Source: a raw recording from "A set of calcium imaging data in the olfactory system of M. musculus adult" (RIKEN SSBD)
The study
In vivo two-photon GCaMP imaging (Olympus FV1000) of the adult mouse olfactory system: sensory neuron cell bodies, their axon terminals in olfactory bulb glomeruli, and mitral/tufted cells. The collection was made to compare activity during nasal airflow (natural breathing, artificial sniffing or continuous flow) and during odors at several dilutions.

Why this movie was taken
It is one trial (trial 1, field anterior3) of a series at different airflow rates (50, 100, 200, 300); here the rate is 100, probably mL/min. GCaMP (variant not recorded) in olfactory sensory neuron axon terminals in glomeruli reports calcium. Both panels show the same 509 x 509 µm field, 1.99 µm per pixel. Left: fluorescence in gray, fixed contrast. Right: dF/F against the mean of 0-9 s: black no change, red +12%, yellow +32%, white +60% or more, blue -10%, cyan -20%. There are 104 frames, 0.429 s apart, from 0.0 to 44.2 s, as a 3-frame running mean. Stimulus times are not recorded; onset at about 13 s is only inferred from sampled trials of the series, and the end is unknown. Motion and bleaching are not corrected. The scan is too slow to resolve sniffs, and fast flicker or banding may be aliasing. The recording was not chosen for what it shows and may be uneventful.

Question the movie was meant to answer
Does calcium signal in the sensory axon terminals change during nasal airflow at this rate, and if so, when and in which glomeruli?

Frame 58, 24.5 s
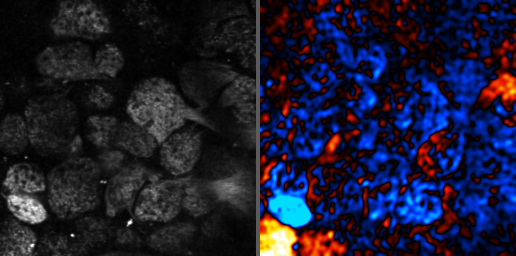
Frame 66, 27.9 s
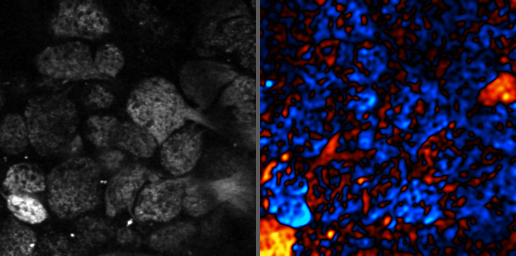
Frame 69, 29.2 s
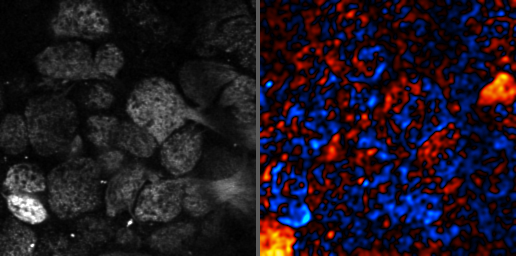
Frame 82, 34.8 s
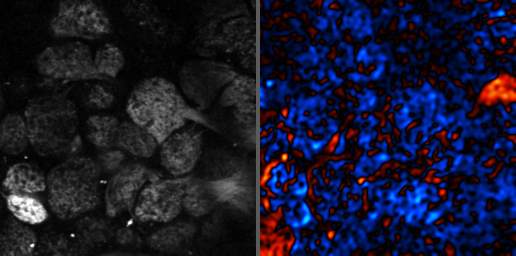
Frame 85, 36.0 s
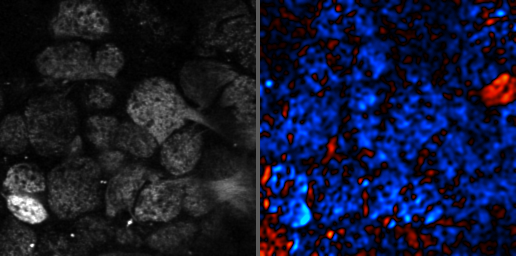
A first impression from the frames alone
Two adjacent, strongly driven glomeruli switch off with very different time constants. Seen: both members begin to fall at about 23.2-23.6 s. One has lost most of its signal by 24.5 s and is near baseline by about 25.7 s, while the other fades smoothly over about ten seconds. The notes fit about 0.7 s and 5 s and report similar values at rates 100 to 300. Established: calcium indicator signals in these terminals usually fall within a few seconds once firing stops. Inference: with the same indicator and a similarly large signal, indicator kinetics alone cannot explain the slow tail. Continued sensory firing (slow ligand release from mucus, slow receptor deactivation) or slower calcium extrusion in one axon group could.

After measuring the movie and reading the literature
Neighbouring smell clusters switch off at different speeds
When the air stream to a mouse's nose apparently stops, the calcium signal in one cluster of smell-nerve endings vanishes within about two seconds while part of the signal in its immediate neighbour lingers for about ten, in all six trials examined from one field; why is not known.

The cause of this difference could not be tested: no nerve stimulation, nasal imaging or airflow trace exists here. What can be counted is the difference itself.

Axons of one receptor type converge on one glomerulus (established), so neighbours are separate channels reported by the same indicator. Below the brightest glomerulus, two strongly driven neighbours begin to fall together near 23.4 s. B reaches 10% of plateau in 1.2-1.9 s and A in 9.8-12.2 s, in 6 of 6 trials. At rate 50 B's plateau is small, so five trials are strong comparisons. Both panels agree, drift is below a pixel, trials are not copies, and the tail fills A evenly and stops at its edge. Three-frame averaging blurs B's fall but cannot produce a ten-second tail.

A does not simply decay slowly. A fast drop precedes a tail with a time constant of 4.9-7.6 s. Against simulated single-exponential decays, two phases are needed in 4 of 6 trials; the main movie and the rate-50 trial do not pass unless A's offset is set to B's. One slow clearance, or saturation, is therefore unlikely: B reaches larger dF/F and leaves no tail.

That supports the first reader's claim that indicator kinetics alone do not explain the tail, but does not choose between its two causes. I lean slightly to waning sensory drive (about 45%): pre-offset kernels underpredict the tail at rates 100-300. A slow second calcium pool in A's axons is nearly as likely (35-40%). A two-pool model with one gain and a 7 s time constant predicts most tails, including rate 50, and misses the main movie (0.33 versus 0.49). The tail also grows with plateau (Spearman 0.94, six trials), less than proportionally. Tail time constants at rate 50 match those at higher rates, so an apparent rate effect is no evidence for drive.

A right-edge glomerulus also stays raised after higher flow, and the suppressed glomerulus recovers over a similar period, so slow recovery may not be private to A.

The record says nothing on decay; the probable source, Iwata 2017, could not be read and may plot these traces. The nearest opened paper, PMC7073388, measures odor decay per glomerulus and finds same-receptor pairs alike. Diverse sensory-input durations are also known. What is left is one pair, in one field, differing after airflow: a new example of a known kind. Brief nerve stimulation would separate clearance from drive.

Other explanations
1. Slow second calcium pool or extrusion phase in A's axons, about 35-40%. For: the shared two-pool model fits five of six tails within about 0.1 and tail rises with plateau. Against: misses 100_1 (0.33 versus 0.49), overshoots at 200-300, and B, with equal or larger dF/F, needs to lack the pool. Not excluded.
2. One slow clearance throughout A: about 5%. Against: fast phase, 4 of 6 trials beyond null with free offset.
3. Indicator saturation or fixed nonlinearity: about 5%. Against: B reaches larger dF/F (3.4 versus 2.1) at similar absolute brightness and falls fast; one-state decay fails. GCaMP level per glomerulus is unknown.
4. Intermixed fast and slow axon populations in A: 5-10%. Uniform tail fraction argues against spatial patches, not fine mixing.
5. Bulbar circuit effect, such as presynaptic inhibition: low, untested. The suppressed glomerulus above A recovers over a similar period (mono tau 2.9-4.7 s).
6. Artefact: under 3% (drift, spill-over, display, averaging checked). The field is a single optical plane, not a projection. The 3-frame mean blurs steps by about 1.3 s and cannot make a 10 s tail. A and B touch the frame's lower edge, so neither is seen whole.

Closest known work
Nearest: PMC7073388 (opened). Same: decay time measured per mouse glomerulus; same-receptor pairs decay alike and prolonged decay is read as prolonged activity. Differs: odor, TAAR glomeruli, no airflow. Left as new: this pair's difference after airflow.
PMC6597857 (opened): sensory terminals, GCaMP6f; durations vary between glomerulus-odor pairs and it cites Spors 2006 for diverse input timing. Differs: single odor inhalations; clean-air responses rare.
PMC13116878 (opened): cites airflow responses in about 50% of glomeruli with glomerulus-specific amplitude; no decay in passages read.
PMC8092659 (opened): loss of the exchanger NCKX4 greatly prolongs receptor-neuron responses, a possible route to slow termination. Differs: knockout, not receptor type.
PMC5960692 (opened): Drosophila receptor axons show on, off and prolonged calcium after 10 s odors. Differs: insect, odor.
PMC6768483 (opened): mouse bulb, pressure and post-odor responses; no slow airflow tail in passages read.
PMC4585128, PMC9352350, PMC7335155 (opened): no comparison of airflow decay in passages read.

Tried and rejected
Withdrawn after re-checking: 'tail does not scale with plateau' (it rises, Spearman 0.94, n=6) and 'rate-dependent decay at the same level favours drive' (mixed phases; tail-only taus agree). 'Two-phase in 5 of 6' by delta AIC narrowed to 4 of 6, because overlapping running-mean frames inflate AIC.
Checked and not the cause: drift, duplicated trials, display panel, a hot edge in A.
Mixed: B-driven linear kernels. A slow tail is not unique to A: a right-edge glomerulus also stays raised after 200 and 300, with a wandering baseline in some trials. Last literature search refused, budget used.

